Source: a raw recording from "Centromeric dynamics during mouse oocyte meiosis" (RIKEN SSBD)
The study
The collection holds confocal time-lapses of mouse oocytes on SUMO, PIAS ligases, Sgo2 and PP2A at centromeres, and on centromeric cohesion.

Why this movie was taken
It is one of several recordings of oocytes expressing mNeonGreen-PIAS1(dn)-CENP-C, listed beside oocytes expressing mNeonGreen-CENP-C without PIAS1(dn), presumably the control. PIAS1(dn) is the dominant-negative C350S form of this SUMO ligase; joining it to CENP-C, a centromere protein, is presumably meant to bring it to centromeres. One fluorescence panel, with no transmitted light: green is the fusion, magenta is H2B-mCherry (chromosomes). Each frame is a maximum projection of 10 planes 2.7 µm apart, so objects at different depths can overlap. 45 frames, about 20.1 min apart, 0 to 882.5 min; 0.068 µm per pixel, field 30 µm. The meiotic stage at the first frame is not recorded, and no treatment during filming is mentioned. Whole-field jumps are probably the microscope re-centring on the chromosomes. Images are smoothed, gamma 0.8, with one fixed contrast per channel for this movie alone, so a weak channel may show mostly background; bleaching is uncorrected.
Question the movie was meant to answer (inferred from the record): in an oocyte expressing this fusion, how do the chromosomes behave over the recording, and where and when, if at all, is the green signal seen?

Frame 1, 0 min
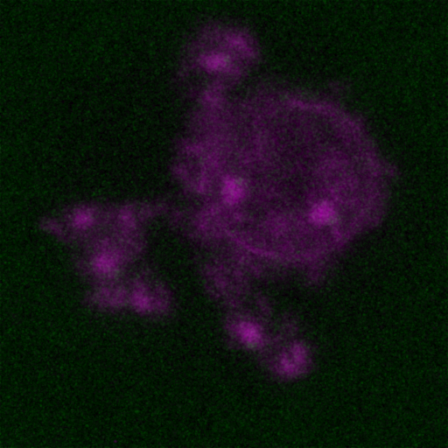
This is the nucleus of a mouse oocyte, where H2B-mCherry marks the chromatin of 20 bivalents, homologous chromosome pairs joined by crossovers and sister-chromatid cohesion. In normal meiosis I the nuclear envelope breaks down, the bivalents condense and align on a spindle, and separase cleaves arm cohesin so that homologs part. Sgo2 and PP2A protect centromeric cohesin, keeping sisters together until meiosis II. CENP-C sits at the inner kinetochore; fusing it to PIAS1(dn) presumably tests whether interfering with SUMO ligation at centromeres disturbs these steps.

The oocyte still has its germinal vesicle, in prophase I. The chromatin is decondensed, with no separate bivalents. It forms a shell about 13 µm across, which fits the rim of a large nucleolus, and strands extend outward from it; this resembles the "surrounded nucleolus" state of full-grown oocytes. The compact bright spots are probably chromocentres, clustered pericentromeric heterochromatin.

The diffuse mNeonGreen fusion is depleted from a round area about 24 µm across that encloses the chromatin. The unlabelled nuclear envelope is therefore probably intact and keeps most of the fusion in the cytoplasm. Only faint traces sit beside some chromocentres. Oocytes expressing CENP-C without PIAS1(dn) already show clear centromere foci at this stage, so the added ligase probably hinders nuclear entry.

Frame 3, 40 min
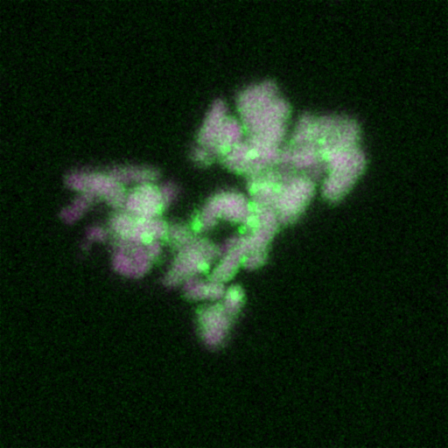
The oocyte has entered meiosis I, and its nuclear envelope has probably broken down in two visible steps. By 20 min the round area that excluded the diffuse mNeonGreen fusion is gone, so the envelope had already become leaky. H2B-mCherry shows compaction at the same time: the perinucleolar shell had shrunk to about 8 µm and thickened, presumably as the nucleolus disassembled. By 40 min the shell is gone, and the chromatin forms short, thick, still crowded chromosome bodies with no aligned plate.

The fusion shows only faint foci at 20 min, then forms bright foci and also coats chromosome arms by 40 min. Foci near both ends of one arched body would fit a bivalent with homologous centromeres apart, since mouse centromeres lie near chromosome ends. Fewer foci than expected centromeres probably reflects overlap and clustering.

Losing the barrier lets a cytoplasmic pool reach the chromatin, but because mixing was visible before the heavy loading, cell-cycle-regulated CENP-C binding or new translation may contribute. Oocytes expressing CENP-C without PIAS1(dn) coat their arms in the same way, so excess CENP-C is a likelier cause than PIAS1's DNA-binding domain. The fusion's effects may still not be confined to centromeres.

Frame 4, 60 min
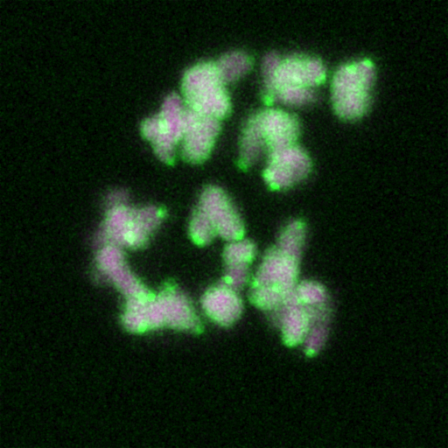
The bivalents are individualizing and redistributing, as expected in early prometaphase I. Chromosome bodies that were crowded and bridged at 40 min are now shorter, smoother and separated by clear gaps. The group still spans about 20 µm, so they have mainly resolved from one another rather than dispersed. Condensin compaction and topoisomerase II untangling probably drive this. Many bodies lie around a chromatin-poor centre; in other mouse oocytes, chromosomes move to the surface of a growing microtubule ball at this stage, but here microtubules are unlabelled and projection could mislead.

The mNeonGreen fusion now marks chromosome tips more clearly. One V-shaped bivalent carries a focus at each free end, supporting the earlier reading: homologous centromeres point apart while arm cohesion, distal to a crossover, probably holds the homologs together near the apex. The arm coat persists and looks somewhat stronger, especially along chromosome edges, so the fusion is still not confined to centromeres. No plate has formed.

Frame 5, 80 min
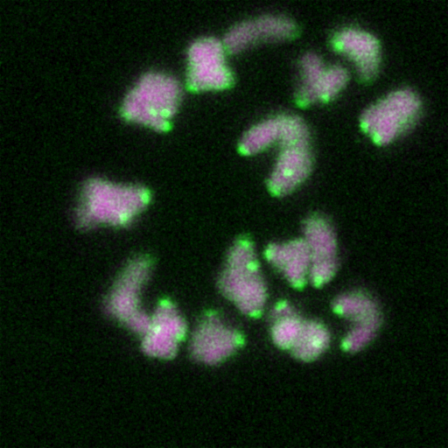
The bivalents are spreading into a ring with their centromeres turned inward, as expected when chromosomes engage a growing microtubule array in prometaphase I. The set has widened from about 20 to 23 µm, and most bodies now stand apart, about 16 to 18 of them, with some of the expected 20 probably overlapping. Around much of the ring, fusion-marked tips face the chromatin-poor centre while the arms point out. This strengthens the microtubule-ball reading: in other mouse oocytes, the "prometaphase belt" has this layout, with kinetochores contacting microtubules and arms probably pushed outward by chromokinesins. Paired foci facing the same way suggest that homologous centromeres are not yet pulled toward opposite poles.

The arm coat of mNeonGreen fusion has weakened while the tip foci stay bright, so the fusion is now more centromere-selective. Loosely bound fusion probably leaves the arms. Bleaching alone fits less well, unless clipped contrast hides dimming in the foci. Homologs still appear joined, and no plate has formed.

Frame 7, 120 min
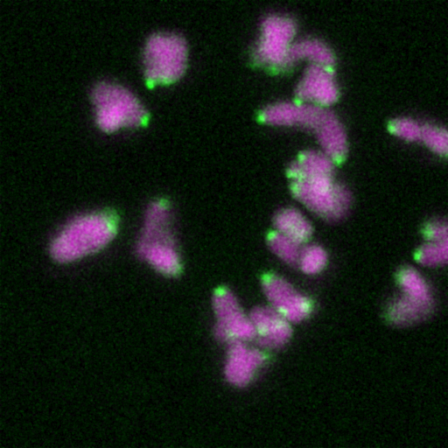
The oocyte is still in prometaphase I, and its bivalents are moving farther apart rather than congressing. The set spanned about 23 µm at 80 min, roughly 26 µm by 100 min, and now runs off the field edge, so chromosomes can no longer be counted. This fits continued growth of an unseen microtubule array, with arms probably still pushed outward. Around much of the periphery, fusion-marked tips still face inward, so many bivalents have probably not bi-oriented. A few carry foci at opposite ends, and one arched bivalent, probably the same one throughout, has opened from about 3.4 to 6 µm between foci without parting. Microtubule pull on homologous kinetochores against arm cohesion could explain this, though tilt in projection could too.

The mNeonGreen fusion has faded further from the arms, while its tip foci persist, some smaller or dimmer. Continued release from arms remains the likelier explanation, but some focal dimming means bleaching or loss at centromeres may contribute.

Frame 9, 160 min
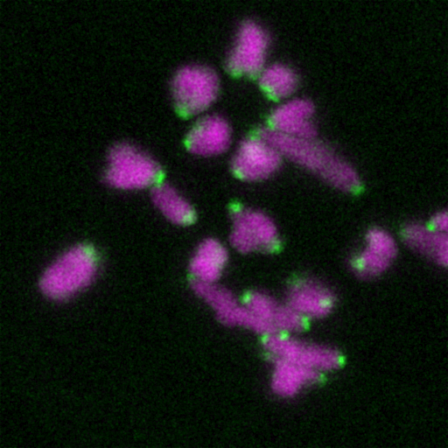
The oocyte's microtubules are probably becoming a bipolar array, and some bivalents are coming under tension between opposite poles. By 140 min several had lengthened with a fusion focus at each end, their long axes running roughly the same way, and that shared direction persists at 160 min. The arched bivalent has straightened: its foci, about 6 µm apart at 120 min, now appear about 7 to 8 µm apart, if overlap has not confused its inner end, yet its chromatin remains continuous. Another bivalent's foci project beyond its chromatin, as if kinetochores pull on the centromeres. Homologs therefore still seem held by arm cohesion, but the spindle itself is unlabelled.

Bi-orientation is uneven. Outlying bivalents keep their foci on the inward end, and one has barely changed since 120 min. Bodies now occupy the formerly chromatin-poor centre, through inward movement or rotation of the set, but form no plate.

The mNeonGreen fusion on arms has faded further, leaving mostly centromere foci.

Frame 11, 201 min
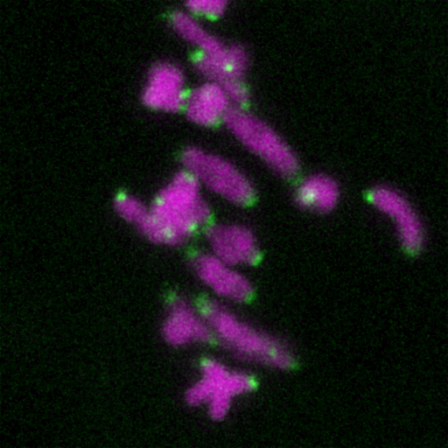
Bi-orientation has spread to most of the visible bivalents, and they are drawing in along the spindle axis without yet forming a plate. By 181 min many had turned and stretched along one shared axis, with a fusion focus at each end. At 201 min most are gathered in a loose band crossing that axis obliquely, and the set's extent along the axis has shortened from about 28 to 23 µm. This strengthens the case for a bipolar spindle, though it remains unlabelled. The longest bivalents span roughly 6 to 8 µm and their chromatin stays continuous, so arm cohesion probably still holds homologs against kinetochore pull; I see no anaphase.

One cross-shaped bivalent fits a crossover partway along the arms: its two focus-bearing arms are separated along the shared axis, while the two unmarked arms are probably the distal ends.

Alignment remains incomplete. A curved and a rounded bivalent lie outside the band, and one body within it keeps both foci on the same side.

The mNeonGreen fusion remains at centromeres, with very little left on arms; unequal foci within a bivalent may reflect depth.

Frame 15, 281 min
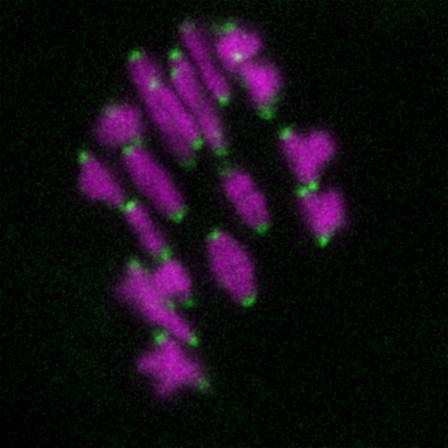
Bi-orientation has become nearly general, but the bivalents have not formed a plate. Most of those visible now lie parallel, each with a fusion focus at both ends, so homologous kinetochores are probably pulled toward opposite poles. No curved or isolated bivalent remains apart from the group. Their shared axis turned steadily by about 20°, suggesting that the unseen spindle rotated with them or the oocyte moved.

Bivalents still sit end to end in staggered rows, spread over about 22 µm along that axis, little changed since 201 min. Tension seems established, whereas the balance of forces that centres chromosomes is not. An oocyte expressing CENP-C without PIAS1(dn) also kept its bivalents staggered for hours, so this need not be an effect of PIAS1(dn).

The longest bivalents remain about 7 to 8 µm. Fusion foci at both ends of most bodies argue against widespread early homolog separation, so arm cohesion probably persists. The fusion remains centromeric, with almost none on arms.

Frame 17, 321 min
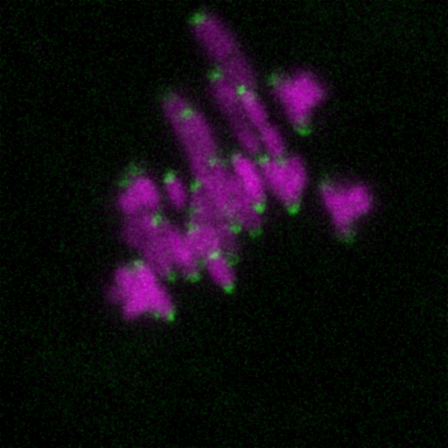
The bivalents are still bi-oriented but have not settled into a plate, although spindle forces have drawn them closer along the shared axis. At 301 min they closed into a more compact, staggered group, shortening along the axis from about 22 to 17 µm while its breadth hardly changed. By 321 min many overlap in a central crowd, while some long bivalents project toward one inferred pole. The set still spans about 17 to 18 µm along the axis, so this is partial gathering at most. Part of the crowding could come from the set rotating in depth.

Two bivalents now stand beside the group, each with two fusion foci spaced along the axis and unmarked arms pointing away. This suggests bi-oriented centromeres with arms displaced to the spindle's outer side.

Two short bodies, about 2.5 µm long, could be single homologs, but overlap could equally hide parts of intact bivalents. I see no coordinated separation, so arm cohesion probably persists broadly. The mNeonGreen fusion remains centromeric, with some foci faint, perhaps from depth or bleaching.

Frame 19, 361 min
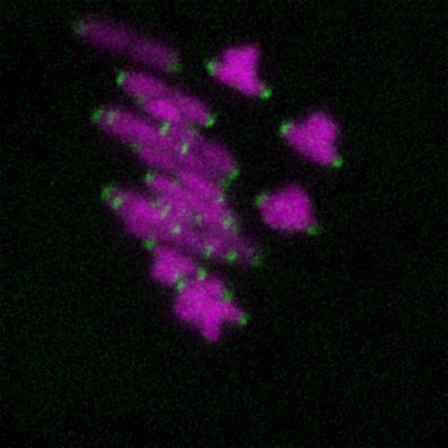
The inferred spindle has swung round, carrying its bi-oriented bivalents with it, but still has not gathered them into a plate. Their shared axis turned by about 30°, nearly all by 341 min, while homologous fusion foci stayed at opposite ends, so kinetochore attachments probably survived the movement; spindle rotation or whole-oocyte movement could explain it.

More bivalents now lie side by side in a broad oblique band, yet the set still spans roughly 18 to 20 µm along the axis. Force balance along the spindle therefore still looks unsettled.

A third bivalent now stands clear beside the two earlier outliers. All three have foci about 4 µm apart along the axis and chromatin bulging away from the group, supporting bi-oriented centromeres with arms displaced outward. The two earlier pairs kept nearly constant spacing, consistent with steady tension against intact arm cohesion.

No isolated single homolog is evident, which weakens the suspicion raised at 321 min, although the central crowd could hide some. The fusion remains centromeric.

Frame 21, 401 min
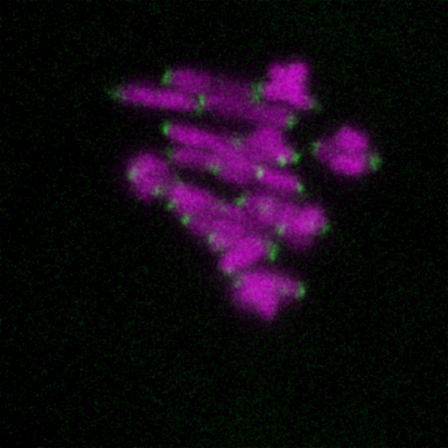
Spindle forces have drawn the bivalents closer together, but they still have not equalized along the shared axis, so no plate forms. By 381 min the set's extent along this axis had shortened from about 20 to 16 µm; by 401 min it was back near 18 µm, with bivalents staggered again toward both inferred poles. This supports ongoing shuffling rather than steady congression, although rotation in depth may contribute. The axis turned by another 10 to 15°, and homologous fusion foci remained at opposite ends.

The three outlying bivalents moved closer to the group, and one has apparently rejoined it. The other two keep foci about 4 µm apart, so their attachments look stable. One now shows two unmarked chromatin lobes beside its centromere axis, probably distal arms on both sides of a crossover.

A rounded body has shifted outward at the opposite edge. Its foci appear closer together, perhaps through tilt or reorientation, but they remain paired on one body, so I see no homolog separation. The fusion remains centromeric.

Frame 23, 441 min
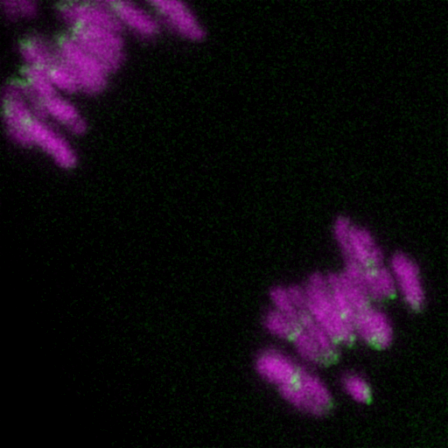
The oocyte has gone through anaphase I: homologs have parted and moved toward opposite poles. By 421 min most bivalents had finally gathered into a band about 10 µm deep along the axis, with fusion foci on both faces, although one still lay outside it and another projected toward the opposite pole. Within the next 20 min they split into two groups about 24 µm apart, along an axis turned by roughly 35 to 45°. Many fusion foci lead on the outer sides while arms trail inward, as expected when kinetochores are pulled poleward and the spindle elongates.

APC/C-activated separase has presumably cleaved arm cohesin, so the fusion did not prevent this step. Anaphase came about 7 h after inferred envelope breakdown, and an oocyte expressing CENP-C without PIAS1(dn) divided about 6 h into its recording, so any delay is modest. No chromatin bridges the gap.

One group runs off the field, so equal segregation is unproven. A small separate body, about 2 µm long, could be a single chromatid or a foreshortened chromosome; sister-centromere cohesion remains unresolved.

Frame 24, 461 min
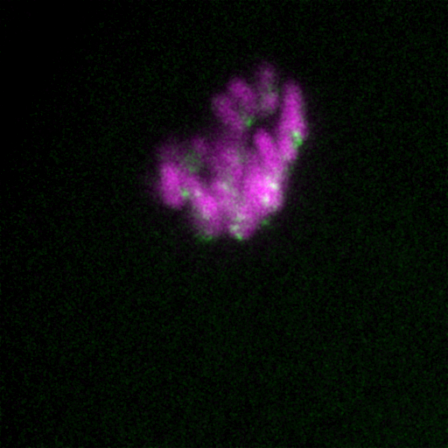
The segregated homologs are now clustering, as expected for late anaphase or telophase I, and the fusion is returning to their arms. The one set in view has become a compact mass about 10 by 12 µm, and most bodies that stood apart at 441 min have merged with it. Arms are still recognizable, so the chromosomes remain condensed; mouse oocytes normally enter meiosis II without rebuilding an interphase nucleus.

The mNeonGreen fusion over the chromatin roughly doubled since 441 min, to more than three times its level just before anaphase, and the foci also brightened. H2B-mCherry rose by only about 30%, so packing or depth explains just part of this. The fall in CDK1 activity between the divisions may let CENP-C bind chromatin more broadly, as it did soon after envelope breakdown; that is a guess. An oocyte expressing CENP-C without PIAS1(dn) does the same, so the ligase is not needed.

Many foci line one side of the mass, while several arms project from the opposite side, so this resembles the set that lay wholly in view before, still led poleward by its kinetochores. The diffuse fusion, which fills the cytoplasm, is brighter ahead of the kinetochores and ends within roughly 10 µm of the trailing side, at what is probably the cell edge. This set has therefore probably moved into the oocyte rather than the polar body. The other set is out of view, and cytokinesis is not shown.

The small separate body is no longer distinguishable, so its identity stays unresolved, and crowding prevents judging whether sisters stay paired.

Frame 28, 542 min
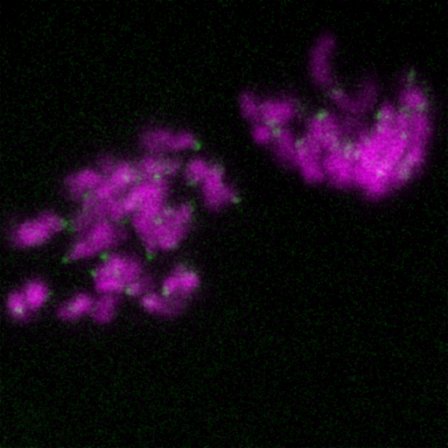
One segregated set is now entering meiosis II. Its chromosomes stay condensed and bunched at 481 min, begin to loosen by 501 min, then spread abruptly from about 13 to 21 µm by 521 min. No decondensed nucleus is seen, which supports direct passage from anaphase I. At 521 min many outlying chromosomes point their fusion foci inward and arms outward, resembling the early meiosis I belt, so a new unseen microtubule array is probably spreading them. By 542 min they are somewhat closer together and less uniformly oriented, with no plate, as in prometaphase II.

The mNeonGreen fusion's arm coat peaks at 481 min, more than five times its pre-anaphase level, and is gone by 521 min. Centromere foci remain, but lose over half their signal between 501 and 521 min. That is too sudden for bleaching alone and coincides with the spreading, so fusion is probably released as the oocyte re-enters M phase, although H2B-mCherry also dims somewhat.

A second set, probably the other anaphase I product, has come into view as a compact crescent. Its compactness and the weaker diffuse fusion around it suggest the polar body, making the spread set the oocyte's, though the boundary between them is not resolved.

Several spread bodies carry closely paired foci at one end, as expected for sisters still joined at centromeres. Crowding leaves some small bodies ambiguous, so I cannot exclude premature separation.

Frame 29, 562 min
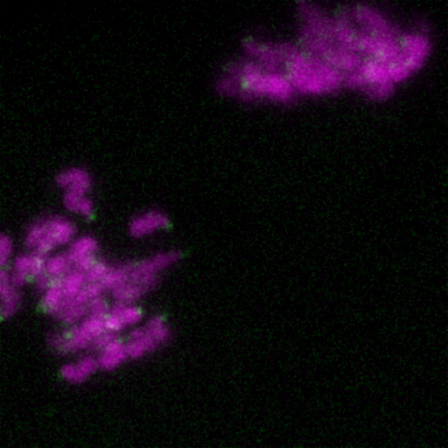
The oocyte's presumed set is coming under directed spindle pull, suggesting that a bipolar meiosis II spindle, unlabelled here, is forming. Chromosomes that pointed in mixed directions at 542 min now lie roughly parallel, in staggered rows without a plate. One edge of the set runs off the field, so they cannot be counted.

Many fusion foci now sit on pole-facing ends with arms trailing inward, and one body tapers toward its focus. Intact sister pairs bi-orienting in meiosis II should instead carry two foci close together near the middle, joined by pericentromeric cohesin. This raises the possibility that some sisters have separated early. Pairs with both sisters attached to one pole, or overlap in projection, could look similar, as could the two short bodies outside the main group, each showing one end focus.

The presumed polar-body set remains bunched, its former crescent now a broad mass with blurred arms. The sets' centres are farther apart in projection, about 22 rather than 15 µm, perhaps from spindle or whole-oocyte rotation. The fusion remains centromeric but weak.

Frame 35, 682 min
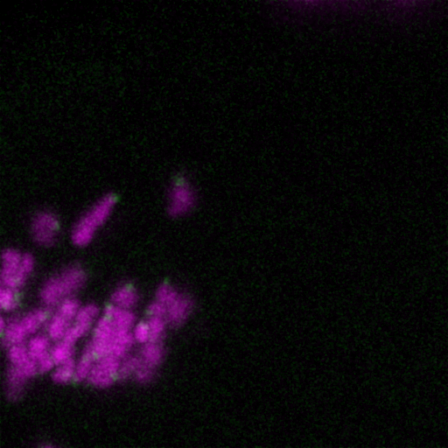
The meiosis II spindle is pulling chromosomes in both directions without holding them at an equator, and premature sister separation now looks more likely. Slim rods leave the main group one by one: by 622 min four lay on one side and one on the opposite side, mostly with a single fusion focus leading outward. At 682 min, one rod is about 4 µm long with its focus at the poleward tip, as expected for a single telocentric chromatid. Unresolved sister pairs attached to one pole could still look similar.

This is not a coordinated anaphase II: most chromosomes remain together, the number of outliers fluctuates, and at 642 and 662 min one pointed its focus back toward the group. Chromatids without a sister cannot establish balanced tension, which could explain this wandering. PIAS1(dn) may have weakened Sgo2-PP2A protection of cohesin in anaphase I, but that is a guess without the control.

The main group forms a broader band of parallel rods, 7 to 8 µm deep, still ragged and cut off by the field. The presumed polar-body set has nearly left view.

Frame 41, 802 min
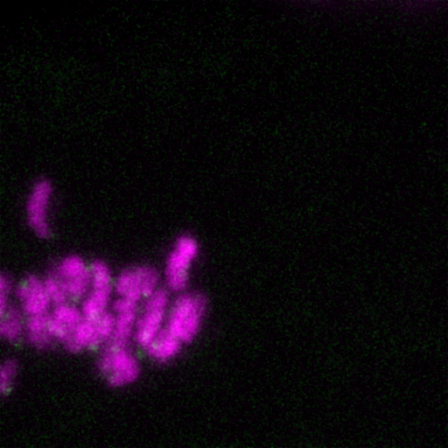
The meiosis II spindle still holds no stable plate, and chromosomes continue to leave and apparently rejoin the main group. They spread at 702 min, and by 742 min five slim or rounded bodies stood apart, the farthest about 10 µm beyond the group. At 762 min these far bodies are gone from view, with several short ones lying close to the same edge, so some probably travelled back, although loss from the imaged depth could explain others. One body lies off the opposite side at 782 min.

By 802 min most chromosomes have closed into a more compact band, about 6 to 7 µm deep, while a curved rod about 4 µm long remains outside it. Its faint focus seems to face the group, unlike the outward-leading foci seen earlier. Such reversals fit single chromatids switching attachment between poles, which keeps premature sister separation likely but unproven.

No coordinated anaphase II occurs, as expected if the normal metaphase II arrest on APC/C persists. The fusion's centromere foci are now faint or undetectable on many bodies, so orientations are harder to judge.

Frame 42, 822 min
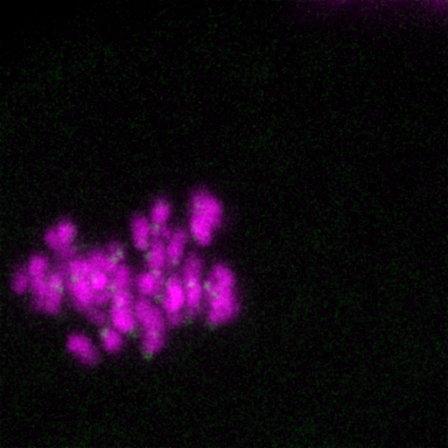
The oocyte's meiosis II chromosomes have loosened again, so the compact band at 802 min was not firmly held. Within 20 min its rows deepened from about 7 to 9 µm along the inferred spindle axis, or about 12 µm with the bodies at its edges. The curved rod that stood apart is no longer separate, so it has probably rejoined the group. No empty midzone divides the chromosomes into two groups, which argues against anaphase II, though a spindle tilting in depth could exaggerate the loosening.

The set now appears to lie wholly in view. Roughly 20 bodies can be picked out, but overlap makes this unsafe as a count. Their sizes differ: several slim bodies about 2 to 2.5 µm long could be single chromatids, while broader ones could be intact sister pairs. One broad body carries two fusion foci close together on one side, as expected for sisters still joined at centromeres. Any cohesion loss is therefore probably partial.

Several slim bodies on one side turn their foci inward, while one across the group leads outward, so attachments remain mixed. The fusion's foci are weak but slightly clearer than at 802 min, so depth or orientation probably contributed to their apparent loss.

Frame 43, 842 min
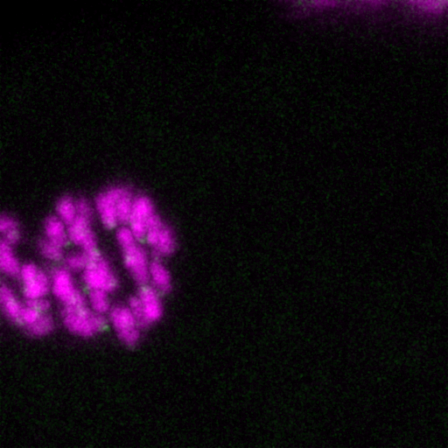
The oocyte's meiosis II chromosomes have drawn together sideways but still form no clear plate, so forces on them probably remain unbalanced. The loose bodies of 822 min now lie within or against a tighter group of roughly parallel, staggered rods. The group still spans about 10 to 11 µm along their shared axis, which has tilted by about 20°, and one side has moved out of view.

No anaphase II is evident. Several chromosomes at the group's edges point fusion foci inward and arms outward, the reverse of chromatids being pulled poleward. With narrow chromatin-poor gaps inside, this could be a ring around spindle microtubules seen obliquely, so a tilted plate cannot be excluded.

One rod about 4 µm long carries a focus near its middle, which fits a sister pair joined at centromeres with splayed arms; two chromatids end to end could look the same. Partial cohesion loss therefore remains possible but unproven. The fusion is still weak and centromeric.

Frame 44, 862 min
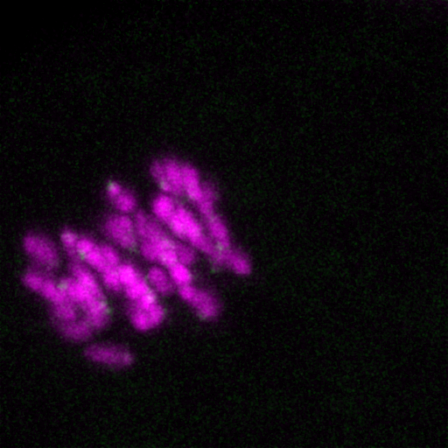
The oocyte's meiosis II chromosomes remain under shared spindle pull but unevenly centred, so they form a broad, staggered band rather than a tight plate. Parallel rods dominate, their common axis turned by another 15 to 20°. The rows are mostly about 8 µm deep, or about 13 µm with the outliers. The chromatin-poor gaps of 842 min have largely closed, so if that was a ring around the spindle, it is now probably seen more from the side.

One slim body about 2.3 µm long leads outward with a fusion focus at its tip, while its neighbour's faint focus points inward. At the opposite side, a rod about 3.3 µm long lies apart and oblique to the others, with no clear focus, so it may be poorly attached. These fit single chromatids, keeping partial sister separation likely but unproven.

No division into two sets is seen, consistent with continued metaphase II arrest. The fusion remains weak and centromeric, and the presumed polar-body set is out of view.

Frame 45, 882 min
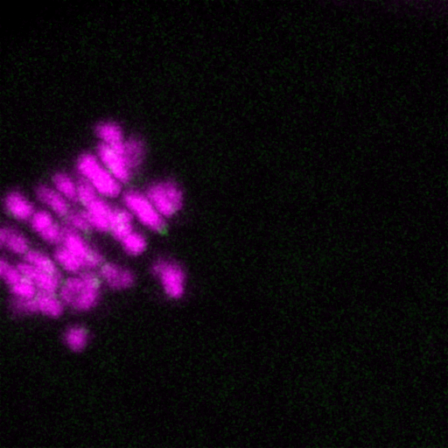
The oocyte's meiosis II chromosomes have loosened again under the same shared pull, and the recording ends without a stable plate. Parallel, mostly short bodies about 2 to 3 µm long stand in staggered ranks with gaps between several neighbours. They cover roughly 10 µm along the axis, or 12 to 13 µm with outliers. No empty midzone divides them, so metaphase II arrest probably still holds.

One rod's fusion focus projects just beyond its outer tip, as if its kinetochore is pulled poleward, while a neighbouring slim body's faint focus faces inward. A body about 2.8 µm long now stands clear on that side, and the earlier oblique outlier may be the small rounded one, now seen end-on. Such mixed attachments fit partial sister separation, still unproven.

The fusion stays weak and centromeric. Over the whole recording, homologs parted near the usual time, whereas sister alignment in meiosis II never stabilized. Two oocytes expressing CENP-C without PIAS1(dn) kept nearly all chromosomes in one meiosis II group, while two further oocytes with the PIAS1(dn) fusion also shed slim bodies. PIAS1(dn) at centromeres is therefore a likely cause, though these few oocytes cannot prove it.

